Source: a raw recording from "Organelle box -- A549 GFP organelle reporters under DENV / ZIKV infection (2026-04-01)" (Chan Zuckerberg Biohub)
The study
Live A549 human lung adenocarcinoma cells, each well carrying one GFP-tagged organelle marker (SEC61B, TOMM20, EEA1 or CLTA), were imaged in 3D every 6 h on a spinning-disk confocal, uninfected or after adding Dengue or Zika virus.

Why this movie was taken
It is one field of many in a systematic collection pairing organelle reporters with label-free images under infection; it was not chosen for any event. This is a Zika-condition field, well D5. Left panel: GFP-CLTA, a marker for clathrin-coated vesicles, as a maximum projection that may not span the whole cell depth; gamma 0.7, and the brightest parts can saturate. Right panel: label-free phase of the same field, one plane, reconstructed from brightfield. There are 4 frames, at 0, 6, 12 and 18 h after the first; filming began a few hours after virus addition, exact delay and dose not given. Scale 0.352 µm per pixel. No channel reports which cells are infected. Contrast is fixed; bleaching, drift and focus are uncorrected. Cells can move, divide or detach unseen between frames. Uninfected and Dengue fields with the same marker exist for comparison.

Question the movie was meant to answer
Do the CLTA-GFP signal and the cells' appearance change over 18 h in a Zika-exposed well, and if so, how?

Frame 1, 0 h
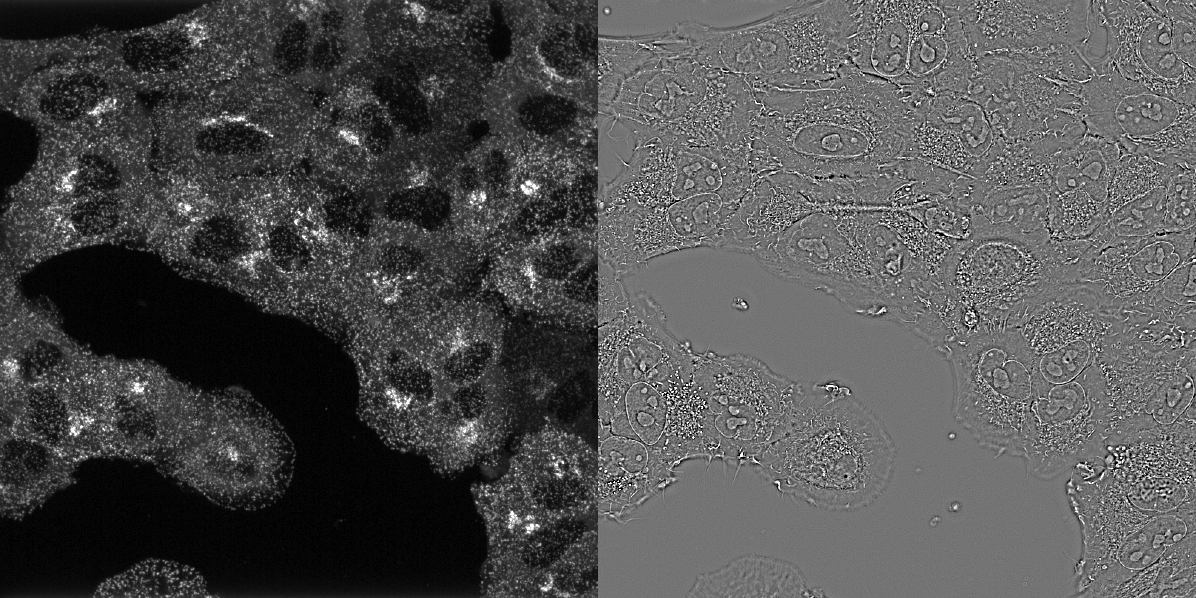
These A549 cells are running clathrin traffic at two main sites. CLTA is a light chain of the clathrin triskelion, which assembles into coats that bend membrane into vesicles. The fine GFP-CLTA puncta scattered over every cell are probably mostly coated pits and vesicles at the plasma membrane, with some on endosomes. Puncta also lie over the otherwise dark nuclei, as expected when a projection includes membrane above or below them. The bright clusters beside most nuclei fit the trans-Golgi network and nearby endosomes, where clathrin sorts cargo toward lysosomes; the haze between puncta is probably unassembled cytosolic clathrin.

In other work, Zika enters largely by clathrin-mediated endocytosis, fuses from acidic endosomes, replicates on ER membranes and leaves through the Golgi. Since filming began hours after virus addition, the first wave of entry may already be over, so the series mainly tests whether later infection disturbs this machinery or the cells.

For now the cells look healthy: they form a flat, cohesive sheet with clear nuclear outlines and prominent nucleoli, and the cell at the tip of the lower island spreads a broad lamella, with puncta along its margin, into open space. Reporter level varies between neighbours, and nothing here identifies infected cells.

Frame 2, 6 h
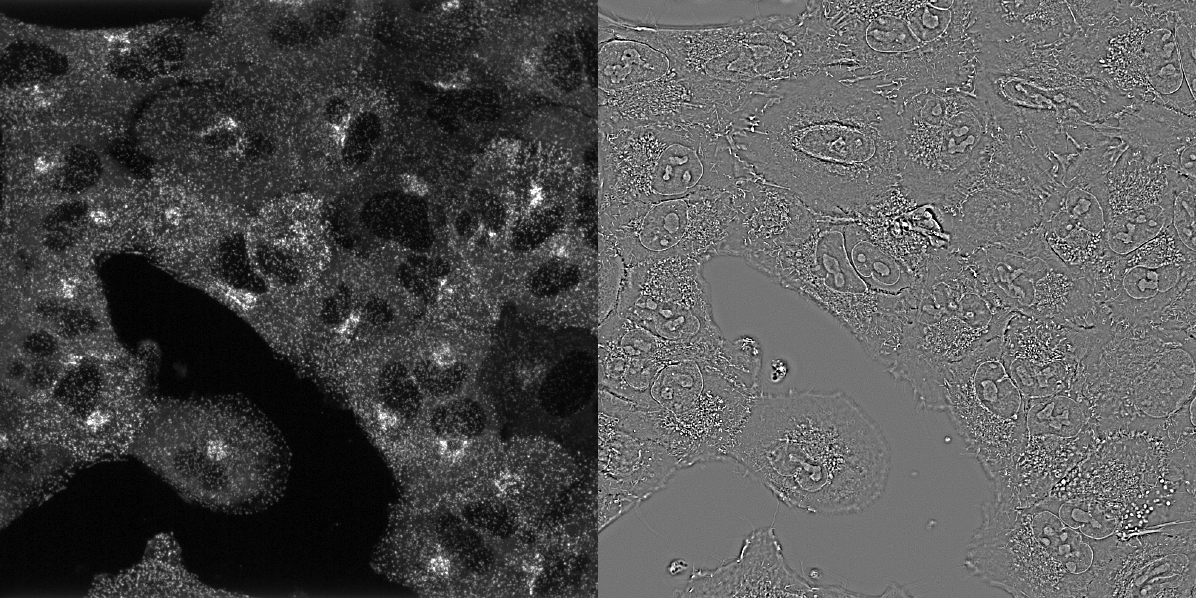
The sheet is closing its wound-like gap: cells on both sides have advanced over the free space, and the narrow end has filled in, so the upper sheet and lower island now meet along a longer front. This probably reflects lamellipodial crawling plus crowding; division could contribute, but none is caught. The tip cell keeps its broad lamella, while the cell below it has swapped a rounded margin for a pointed one, so edges are still being remodelled.

Clathrin organization is largely preserved. GFP-CLTA puncta still cover the cells and compact juxtanuclear clusters persist, arguing against wholesale loss of coats or dispersal of the trans-Golgi network. In the large upper cell, the long perinuclear arc has become a shorter, branched cluster, within the range expected of Golgi repositioning in moving cells.

A few rounded, refractile bodies, one with faint GFP, sit by the island's edge, possibly blebs or cell remnants. Most nuclei and nucleoli look intact, so nothing here points clearly to Zika damage.

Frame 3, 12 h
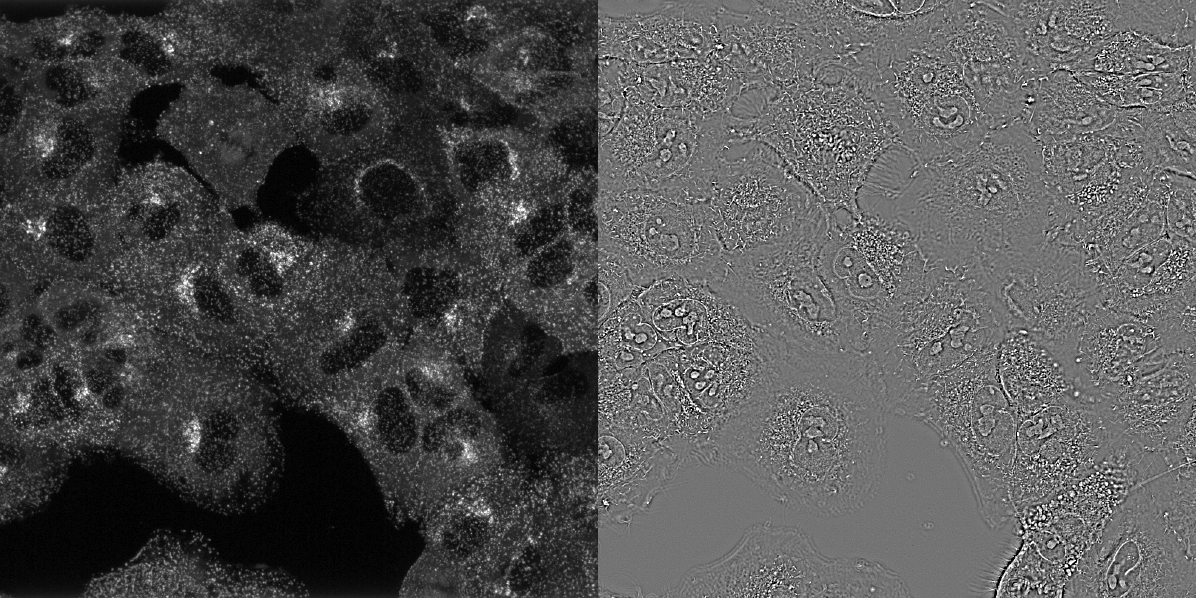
The advancing cells have now closed the upper arm of the gap: the sheet meets the island in a nearly continuous layer, and the tip cell, once facing open space, contacts neighbours above it. The cell below has replaced its point with a broad lamella, a return to active spreading.

Elsewhere one cell, probably the large upper one, is dividing. It has pulled in its margins, exposing bare substrate while retraction fibres hold its former footprint, and it has lost its nuclear outline and juxtanuclear cluster. At its centre GFP-CLTA forms two hazy lobes on either side of a thin dark band, as expected of a metaphase spindle flanking a chromosome plate. In other work clathrin light chain A concentrates on the mitotic spindle (PMC2994903), where clathrin stabilizes microtubule bundles, and clathrin-mediated endocytosis shuts down until late anaphase (PMC3924242). Detectable puncta here are about half as dense as in neighbours, probably because the cell is thicker and hazier and its coats are reorganized. Uninfected wells contain cells with the same shape and lobes, so nothing in this contraction calls for a viral cause.

A cell beside the new gap carries a GFP-CLTA arc around much of its large nucleus. Similar wrapping was present at 0 h and occurs in uninfected wells, so it is weak evidence of infection. Most other cells keep puncta and juxtanuclear clusters, so there is no field-wide clathrin disruption.

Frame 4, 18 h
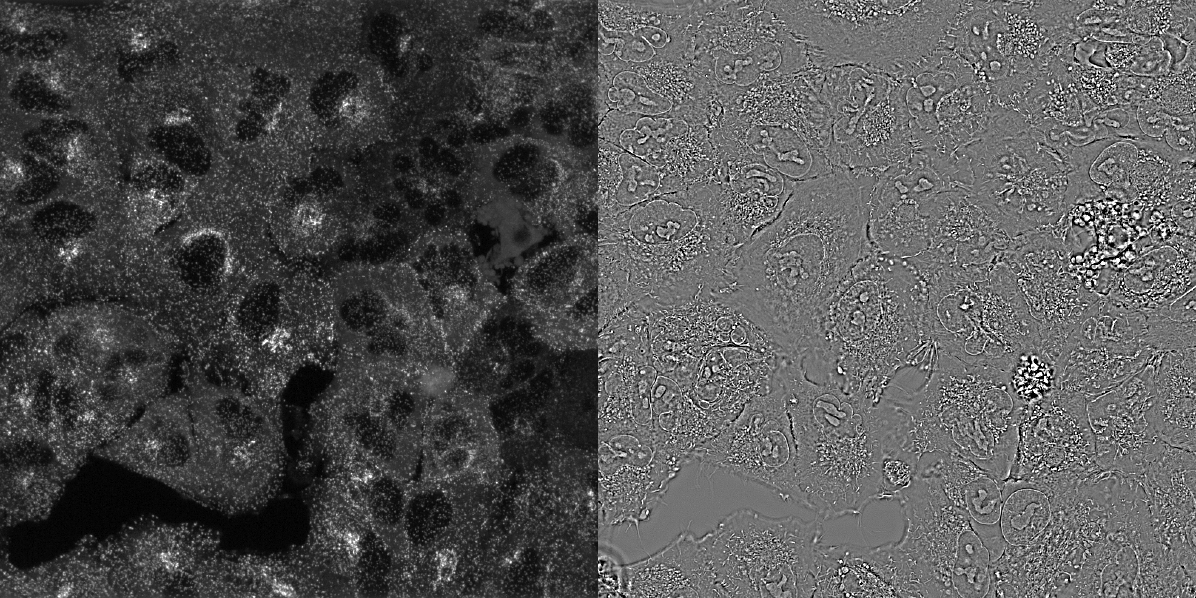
The opening in the upper sheet has closed: intact nuclei and juxtanuclear GFP-CLTA clusters now occupy the dividing cell's area, as expected if it completed division and respread, though daughters cannot be traced. The tip cell's place is taken by two smaller cells sharing a straight seam, each with a nucleus and clathrin cluster. They are probably its daughters, but a neighbour could have moved in. The cell below has advanced, shrinking the lower gap.

Cell damage is now clearer. On the right, a cell has shrunk from its neighbours into a coarse, refractile, vacuolated mass; its GFP-CLTA is haze almost without puncta, as expected if coats are lost in a dying cell. A granular round body nearby, with a blurred GFP patch, is probably a remnant above the sheet. Zika can kill A549 cells (PMC9431523), but sporadic death occurs without virus. Beside the dying cell, a dim cell holds about ten rounded GFP-poor profiles, roughly 6-8 µm across, around one clathrin cluster. They carry overlying puncta as nuclei do and lack bright refractile vacuoles, so a multilobed or fragmented nucleus, perhaps after faulty mitosis, is likelier than vacuoles.

Elsewhere puncta persist. Juxtanuclear clusters have dimmed by about 29% since 0 h, but the 23-29% fall in three uninfected fields argues that bleaching or culture change, rather than Zika, explains it.

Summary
Clathrin coats cargo-carrying membrane at the cell surface, the trans-Golgi network and endosomes. Here GFP-CLTA marked scattered puncta, probably surface pits and vesicles, and juxtanuclear clusters fitting Golgi and endosomal sorting sites. At 0 h these A549 cells formed a cohesive sheet around open space. They advanced into it, probably by lamellipodial crawling, so bare substrate fell from about 25% of the field to 17, 13 and 4%. At 12 h one cell had contracted, leaving retraction fibres and losing its nuclear outline and clathrin cluster; two hazy GFP-CLTA lobes flanking a dark band fit a metaphase spindle. Nucleated cells occupied its area at 18 h. Two smaller cells replacing the tip cell at 18 h are probably daughters. Clathrin puncta persisted throughout, while juxtanuclear clusters dimmed gradually by about 29%. At 18 h one vacuolated, refractile cell and a granular round body gave the clearest evidence of damage, and a neighbouring cell showed about ten small GFP-poor profiles, probably an abnormal nucleus.

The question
Both readouts change, but most of the change is shared with uninfected wells. Puncta remain in most cells in all four frames, so clathrin coats are not lost across the field. The clusters fade steadily from 0 h; the same measurement falls 23-29% in three uninfected fields, so the fading needs no viral explanation. Uninfected cells also spread into gaps and divide with the same spindle-like GFP-CLTA pattern. What is left as a possible infection effect is late degeneration in very few cells: a similar collapsed, refractile cell with hazy GFP-CLTA appears at 18 h in one of two other Zika fields and in none of three uninfected fields, though those contain a rounded, beaded cell and one rimmed with refractile vesicles. These numbers are too small, and no infection marker exists, to assign the death to Zika.

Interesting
1. GFP-CLTA wraps nuclei as arcs, in an arc at 0 h, two cells at 12 h and a partial arc at 18 h. Uninfected cells, especially large ones, show such arcs too, so normal Golgi or endosome positioning is the simpler explanation. Co-staining for TGN46, EEA1 and Zika envelope protein, with arc counts in both conditions, would test for any viral excess.

2. Crowded dark profiles have two likely meanings. In the lower-left island at 12-18 h, label-free outlines and nucleoli match many of them, so they are mainly packed or lobed nuclei. The ten or so smaller ones at upper right at 18 h lie around one clathrin cluster in a dim cell, close to where a dim cell had one large nucleus at 12 h; they may be a fragmented nucleus after faulty mitosis, with moderate confidence. Zika can cause multipolar spindles in HeLa cells (PMC5303270), but uninfected cancer cells also missegregate chromosomes. DNA and membrane dyes in full 3D stacks, with infection staining, would decide.

3. The dying cell at 18 h combines coarse vacuolation with diffuse GFP-CLTA. Zika can drive ER-derived vacuolation and paraptosis-like death (PMC6971992), but ordinary degeneration could look the same. Coats may disassemble before lysis; I am moderately sure of the association, not the order. Imaging every few minutes with a viability dye and a viral reporter would establish timing and link to infection.

